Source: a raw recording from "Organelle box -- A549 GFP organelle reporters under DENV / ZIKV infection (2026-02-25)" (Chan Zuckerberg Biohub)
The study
Live A549 human lung adenocarcinoma cells, each well carrying one GFP-tagged organelle marker (EDC4, MAP1LC3B, NCLN, ATP1B3 or GOLGA2), were imaged in 3D every 6 h on a spinning-disk confocal, in two uninfected wells, one Dengue-virus well and one Zika-virus well. The collection allows organelles and cells to be compared across conditions over time.

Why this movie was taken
It is one field of uninfected control well A3, one of 17 control fields for this marker (wells A3 and B3); it was not chosen for what it shows. Left, grey: GFP-tagged NCLN, an endoplasmic reticulum marker, as the archive's maximum projection, which may not span the cells' whole depth; reduced in size, gamma 0.7, fixed contrast, brightest parts can saturate. Right, grey: label-free phase of the same field, one plane, reconstructed from brightfield. Scale 0.352 µm per pixel. Only four frames, at 0, 6, 12 and 18 h after the first; cells can move, divide or detach unseen between them. No correction for bleaching, drift or focus was added. There is no nuclear, membrane or infection channel. Fields of one well may overlap and are not independent replicates.

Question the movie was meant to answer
Without virus, what do the ER reporter's distribution and brightness, and the cells' shape, number and arrangement, look like over 18 h, as a baseline for the infected wells?

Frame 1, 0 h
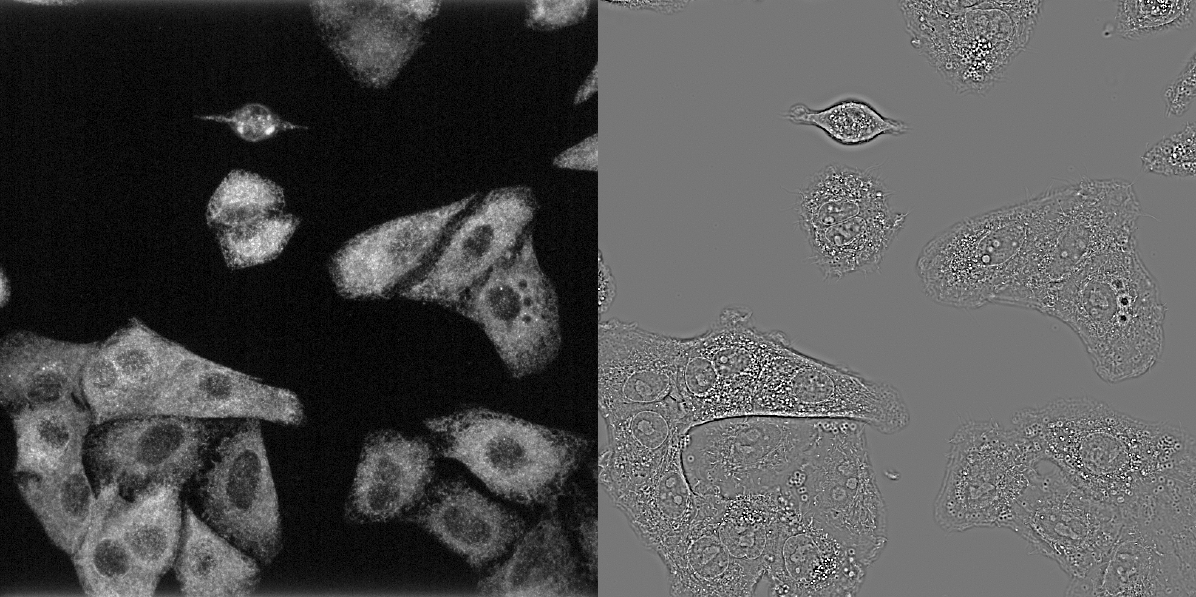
These A549 lung carcinoma cells carry GFP on nicalin (NCLN), an ER membrane protein. In other work, nicalin, TMEM147 and NOMO join the Sec61 translocon when ribosomes make multi-spanning membrane proteins (PMC9630114). Here the signal shows where nicalin-bearing ER lies, not how active its translocons are. Dengue and Zika viruses build their replication compartments from ER membrane; this uninfected field shows how much the ER and the cells vary without virus.

The cells are subconfluent, spread flat in islands with open substrate between them. Their ER fills the cytoplasm as a fine, grainy network, densest around the nucleus and thinning to a lacy fringe at the edges. Nuclei stand out as dim ovals because ER is excluded from their interior; the weak signal over them probably comes from ER above or below. Round gaps beside one nucleus match refractile bodies in phase, probably vacuoles or lipid droplets displacing ER.

Reporter level already differs between neighbours, through expression or ER packing. One isolated cell has drawn into a compact spindle with two thin processes and bright, clumped ER; it could be stressed, poorly attached or near division. Below it, two bright ER masses flank a dim cleft, where phase shows two oval nuclei with nucleoli pressed side by side inside one shared outline fringed by fine fibres. They are interphase nuclei, so this is two adherent cells, perhaps sisters, or one binucleate cell, not a cell in mitosis.

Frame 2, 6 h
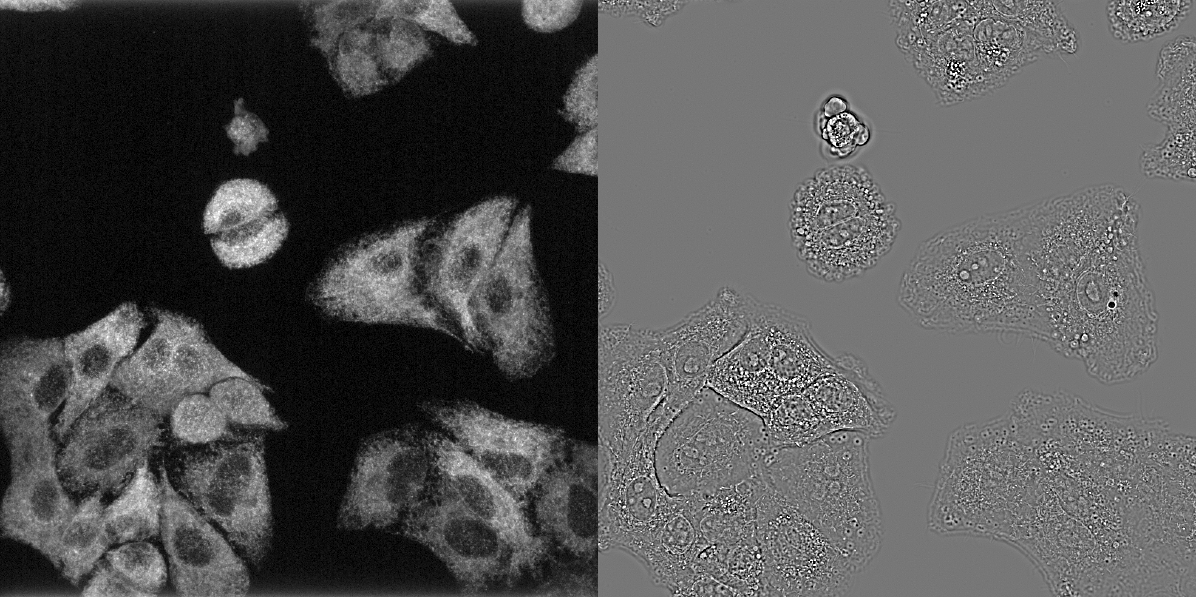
The islands stay attached, spread and gain cells while keeping the same ER layout: dense around the nucleus, lacy at the edge. ER-bearing area grows from about 38% to 44% of the field, yet median brightness is unchanged, so the larger changes belong to individual cells.

The isolated spindle cell has lost its long processes and bright ER clumps and collapsed into a small body with large blebs and about 30% less total NCLN signal. It is probably dying, perhaps by apoptosis, which makes stress or poor attachment likelier than approaching division.

Below it, the ER pair has become circular in outline without contracting: its footprint is about 13% larger, and small blebs now ring it. The two nuclei and the cleft persist, so this is still two adherent cells or one binucleate cell.

Two divisions have probably passed unseen. At the lower-left island's free edge, where three nuclei lay among dense granules, there are now four: two sit in smooth, similar-sized, ER-bright bodies whose nuclei are poorly defined in NCLN but visible in phase, as expected of recent daughters. At the top of the field, one dim cell with a single nucleus and granule cluster has been replaced by two equally dim cells, each with its own nucleus and granules, as if the daughters had shared out both.

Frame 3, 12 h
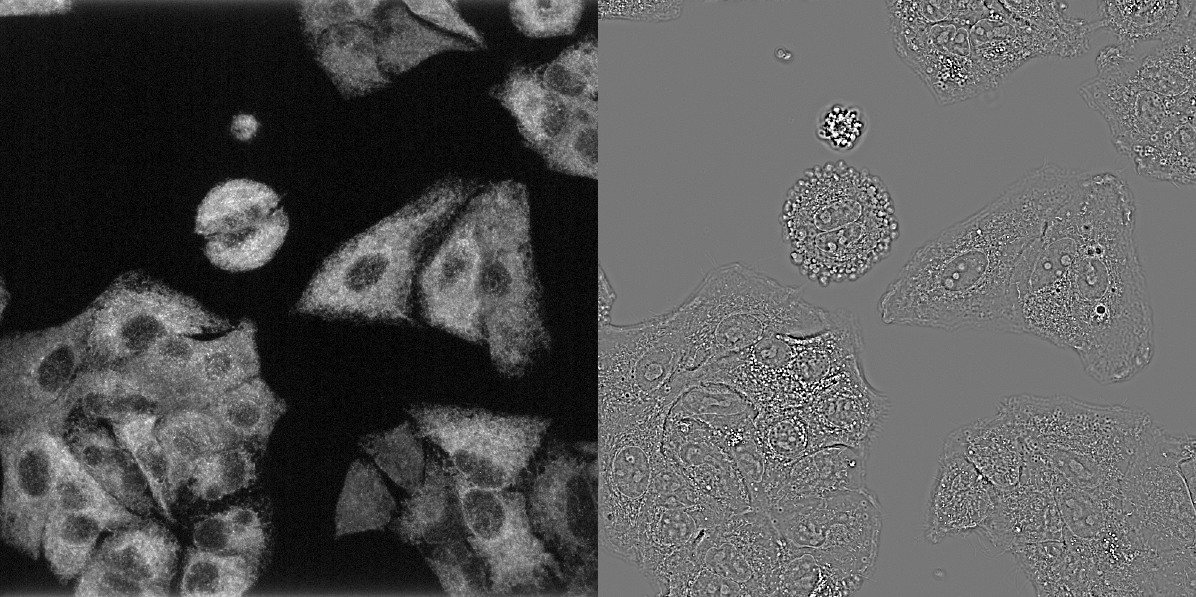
The lower-left island gains cells without losing its ER organisation: outlined nuclei rise from about 13 to 16, though cells also cross the field's border. Four granule-rich nuclei still lie at its free edge. Where the two smooth bodies were, one cell is now flat with a clear nuclear void; the other is still domed and blurred in NCLN, though phase shows its round nucleus. This supports recent daughters re-spreading at different rates, although individual cells cannot be matched with certainty.

At the lower-right island's edge, two small, angular cells with dim, even NCLN signal and poorly defined nuclear voids replace one larger cell. Their mean brightness is close to that cell's 6 h earlier, so they are probably its daughters and their low reporter level was inherited rather than newly lost.

The collapsed cell has shrunk to a tight, beaded, refractile cluster with about 60% less total NCLN signal than at the start, strengthening the case for death. The round pair is blebbed too: rounded blebs stud its whole margin, beyond the edge of its ER. Its ER stays bright and its two nuclei and their nucleoli are intact, so it looks alive. In other cells, blebs also form and retract without death (PMC6414319).

Cells have moved in at upper right, with no field-wide brightness change. Division, migration, blebbing and isolated death are thus part of the virus-free baseline.

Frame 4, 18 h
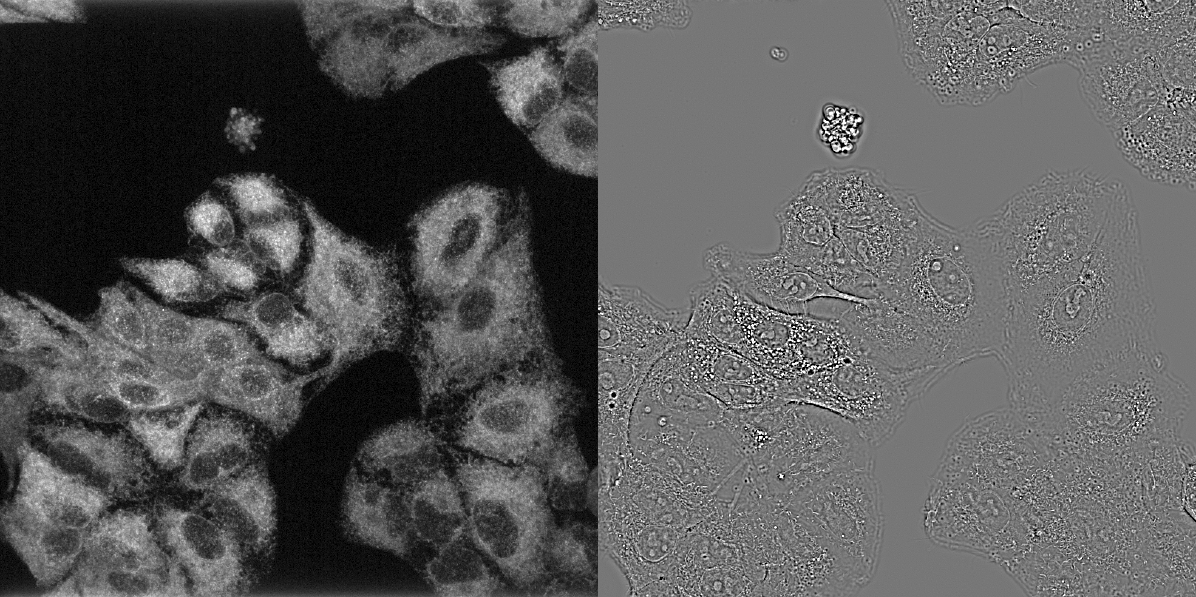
The islands are merging into a more continuous sheet as cells spread and meet at their free edges; ER-bearing area now covers about 59% of the field. The triangular cell of the central trio, recognisable by its round nucleoli, now bridges toward the lower-left island, its lacy ER reaching into the broad margin, while its former neighbours meet the lower-right island. Open substrate remains between them.

The round pair is gone as such. Four compact cells, each with its own nucleus and ER massed to one side of it, meet at a common point on its site. Together they cover roughly the pair's former area and carry a similar total NCLN signal, and their margin is now flat instead of blebbed. Division of both halves is therefore likely, with each cell's bright ER reflecting tight packing more than new NCLN. Two further ER-bright cells border them and probably moved up from the lower-left island.

Where the two dim, angular cells lay, cells now show nuclear voids and textured ER but remain much dimmer than their bright neighbour, favouring re-spread daughters of a low-expressing cell. The dead cell remains one beaded, weakly labelled cluster, little changed in size or total signal since 12 h.

ER elsewhere stays perinuclear and lacy-edged without a clear field-wide brightness shift, so virus-free ER rearrangement here mainly follows cell shape.

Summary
A549 cells anchor nicalin (NCLN) in the ER membrane; in other work it joins the Sec61 translocon while multi-spanning proteins are made (PMC9630114). Its GFP signal shows an ER dense around the nucleus and thinning to a lacy margin, reshaped as each cell spreads, rounds or touches neighbours. At 0 h flat cells formed separate islands. An isolated spindle cell collapsed and blebbed by 6 h and was a small beaded, weakly labelled cluster at 12 and 18 h, consistent with death. Between 0 and 6 h one cell at the top of the field was replaced by two, and two smooth bodies appeared at the lower-left island's edge; by 12 h one of these was flat with a clear nucleus, so they were probably re-spreading daughters. A compact pair, or one binucleate cell, kept two nuclei and a divided ER through 12 h while blebs spread around its margin; at 18 h four compact, nucleated cells occupied its site with a similar total signal, probably through division. By 18 h a cell, probably from the central trio, joined the lower-left group, and the islands were merging.

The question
The movie answers this partly. All four frames show perinuclear, lacy-edged ER, and median brightness varies by only about 5%, while individual cells differ with shape, ER packing or expression. Two other control fields dimmed by 10–15% over the same time, so a modest decline also belongs to the baseline, whether from bleaching or spreading. Shape and arrangement change more: ER-bearing area rises from about 38% to 59% of the field, one cell collapses (0–6 h), the lower-left island fills in (from about 11 outlined nuclei at 0 h to 16 at 12 h), and islands merge (12–18 h). Cell number clearly rises, but cells enter and leave the field and borders are unclear, so I give no total. One field without bleaching correction, possibly missing some cell depth, cannot set the normal range. Six-hour gaps hide divisions and make identities uncertain. Compact bright ER, blebbed margins and dying cells occur without virus, so none alone indicates infection.

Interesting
1. One rounded unit with two nuclei and two ER masses persists from 0 to 12 h, becomes ringed with blebs, then gives way to four cells on about the same area. Two sister cells may have divided nearly together, or a binucleate cell may have divided abnormally. Other control fields also contain rounded, cleft pairs with beaded margins, so the form is not unique. Confidence is moderate for division, low for which kind; imaging every 10 min with DNA and membrane labels would decide.

2. Adjoining cells often show dark seams in NCLN where phase shows continuous cell material, as in the central trio at 0–12 h. NCLN-bearing ER may be sparse in thin, overlapping margins, perhaps because actin excludes it. The seams are clear but their cause is a guess; imaging a second ER marker with membrane and actin labels in 3D would test it.

3. Traits seem to pass to daughters. Granule-rich cells persist near the lower-left island's free edge, their nuclei rising from three to four; at the top of the field one granule cluster becomes two as one cell becomes two; and a dim cell at the lower right gives way to two equally dim ones. Granules may be lipid droplets or lamellar bodies, shared out at division along with a lineage's reporter level. Evidence for inheritance is moderate; lineage tracking with lipid-droplet and lysosome dyes would test it.

